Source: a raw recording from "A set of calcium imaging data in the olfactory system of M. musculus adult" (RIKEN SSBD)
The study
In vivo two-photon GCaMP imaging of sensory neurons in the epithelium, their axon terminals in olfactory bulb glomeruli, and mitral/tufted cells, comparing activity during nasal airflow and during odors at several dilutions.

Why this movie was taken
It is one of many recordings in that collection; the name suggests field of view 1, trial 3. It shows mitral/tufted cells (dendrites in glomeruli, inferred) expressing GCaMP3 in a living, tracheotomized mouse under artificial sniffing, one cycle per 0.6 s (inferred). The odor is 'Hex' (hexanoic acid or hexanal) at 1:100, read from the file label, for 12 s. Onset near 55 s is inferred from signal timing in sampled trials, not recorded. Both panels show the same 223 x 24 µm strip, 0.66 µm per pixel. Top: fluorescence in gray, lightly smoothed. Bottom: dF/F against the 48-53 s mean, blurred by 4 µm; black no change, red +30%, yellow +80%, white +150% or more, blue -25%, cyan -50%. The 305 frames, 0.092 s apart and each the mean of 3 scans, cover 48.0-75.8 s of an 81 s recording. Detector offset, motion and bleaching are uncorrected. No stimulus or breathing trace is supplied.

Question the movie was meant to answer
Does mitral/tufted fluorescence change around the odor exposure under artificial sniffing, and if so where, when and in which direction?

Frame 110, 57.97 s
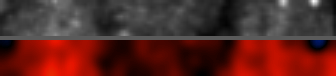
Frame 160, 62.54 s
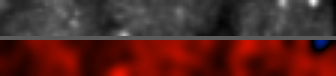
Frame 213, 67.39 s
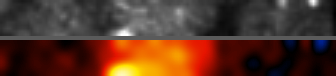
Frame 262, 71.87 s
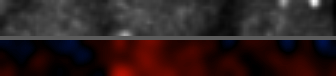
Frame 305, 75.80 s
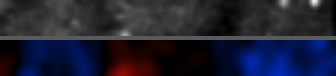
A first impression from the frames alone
Large late step of calcium close to the inferred odor offset, on top of a slow climb. Seen: after a climb to about +30%, the middle tufts step up from 66.8 s to about +55% at 67.39 s and +76% near 68.1 s, while both flanks are fading. The notes report the same step near 67 s in three repeats. Known: slowly facilitating glutamate input can explain a climb, and adaptation lowers output in other glomeruli. Neither readily gives a second, abrupt and larger phase. Inferred: the step begins about 12 s after the first response, so it may be an offset response, either disinhibition when odor-driven interglomerular inhibition ends or relief of receptor block as odor concentration falls. Receptors silenced at high concentration could fire as the odor washes out; I have not seen this tested for this glomerulus.

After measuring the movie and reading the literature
One glomerulus brightens most near odor's end
In a mouse smelling an odor for a stated 12 seconds, one cluster of olfactory bulb output-cell dendrites brightens slowly and then jumps to its largest signal about 12 seconds after the odor response began, in four of four repeats, but whether the end of the odor causes the jump was not tested.

A strip of mouse olfactory bulb holds three territories, probably glomeruli, filled with mitral/tufted dendrites. The flanks respond to odor at once and pulse with each artificial sniff. The middle one hardly pulses before odor, climbs slowly, and gives its largest signal very late.

What cannot be tested comes first. Odor duration never varies, there is no blank, no valve or odor trace, and no movie of the sensory axons. The link between the late rise and the end of odor is therefore an inference from timing. I also tested whether the flanks mark the odor's end. They do so sharply in only one of four trials; in the others the left flank's fall near 67 s is no larger than its falls earlier in the odor. I withdraw that argument, and the right flank is not falling at the main movie's step at all.

The late rise itself is real. In the main movie the middle signal goes from 0.29 to 0.63, and its slope increases about twelvefold at 66.85 s. Four of four trials break, at 66.85-67.20 s, with nearly equal later slopes; 19 of 20 placebo windows give far smaller slopes, the exception being an earlier, smaller rise in trial 1. Essentially every pixel of the territory takes part, in the pattern of the climb. Drift has a peak near the step in the main movie, but two trials step without one. Averaging three scans and a 4 um blur could not produce a rise confined to one territory.

The rise begins 11.6-12.1 s after the first odor response, against a stated exposure of 12 s. An offset response is thus the best reading, about 75%. A facilitating or threshold event timed from onset, about 20%, is the main rival.

The mechanism is untested. Release of inhibition within the bulb, proposed for mouse OFF responses in this compartment (PMC13066794), and relief of block or silencing in sensory neurons are nearly equal. Against the first, the territory never falls below baseline during odor and its neighbours do not switch off sharply. Against the second, it climbs for seconds at full odor.

Offset responses are already in print for mitral/tufted glomerular dendrites, juxtaglomerular neurons tested with three odor durations and occasional mitral cells; slow climbs to hexanoic acid appear in glutamate imaging. What is left is a climb and a larger late phase in one territory, four of four times. I could not read the source paper, which may plot it. A clean but ordinary case.

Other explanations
1. Relief at the sensory neuron as odor concentration falls (receptor block or depolarization silencing ends): 27%. For: fits a weak ON and larger OFF. PMC7198493 shows depolarization-induced silencing, but in OMP knockouts or cAMP overload. Against: M climbs for several seconds at full odor. Untested.
2. Facilitation or a threshold event timed from onset: 20%, raised because the flanks do not confirm an offset and because a smaller rise precedes the step. For: hexanoic acid can drive slowly facilitating glutamate (PMC8059884). Against: a roughly 10- to 18-fold slope change within 0.4 s of 12 s in 4 of 4 trials, decaying after about 68.4 s. Only varied duration can exclude it.
3. Delivery transient at valve closure (pressure or concentration): 10%. Against: M has little airflow-linked signal before odor (0.007-0.014, R 0.08-0.10) and neither flank jumps up. A concentration pulse seen only by M is not excluded.
4. Cortical feedback, or an offset cause not listed: 8%.
5. Motion, focus, bleaching, display or averaging: 2%. Against: 4 of 4 trials, one territory, two without a drift peak.
6. Other: 3%.

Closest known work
NEAREST: PMC13066794 (passages read). Mitral/tufted glomerular dendrites in Thy1-GCaMP6f mice, 5 s odors: separate subpopulations respond at onset and offset; release of inhibition is proposed. Same: compartment, calcium signal, offset-preferring signal. Left as new: a climb and a larger late phase in one territory, with a 12 s odor and artificial sniffing, in 4 of 4 trials; this is a detail, not a new phenomenon.
PMC3578271 (passages read): juxtaglomerular OFF cells whose latency follows odor duration, the decisive test missing here. Differs: interneuron somata, isoamyl acetate.
PMC4219419 (passages read): slow-rise responses to long odors; mitral cells occasionally show off-responses. Differs: cell bodies.
PMC8059884 (passages read): slowly facilitating glutamate, hexanoic acid as an example, and slow responses recruited in weakly driven glomeruli at high concentration. Explains the climb; passages read do not describe the late step.
PMC7198493 (passages read): depolarization-induced silencing in OMP knockouts; mechanism only.
PMC7335155 (passages read): mixture antagonism in sensory neurons; no offset burst in the passages read.
PMC3610170 (passages read): offset signals from sniff bursts in awake mice; unlikely here, since R's rhythm is steady.

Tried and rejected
WITHDRAWN: that the left flank's fall marks the odor's end in every trial. A break fit with sniff rhythm and a comparison with earlier falls support it in 1 of 4 trials only. The R dip during M's burst (trial 1 clear, trials 2 and 4 slight, trial 3 none) is too inconsistent to use.
REJECTED AS CAUSES: motion (two trials without a drift peak); saturation; repeated frames; a general brightness change (flanks do not share it); loss of artificial sniffing (R's rhythm 0.101 to 0.091 in the main movie).
NOT USED: sniff phase of M, because its modulation is small and the sign ambiguous; a travelling wave in M, because patch breaks differ by at most 0.3 s with no consistent order. The gray panel shows the same rise and timing, but its amplitude depends on an unknown black level.

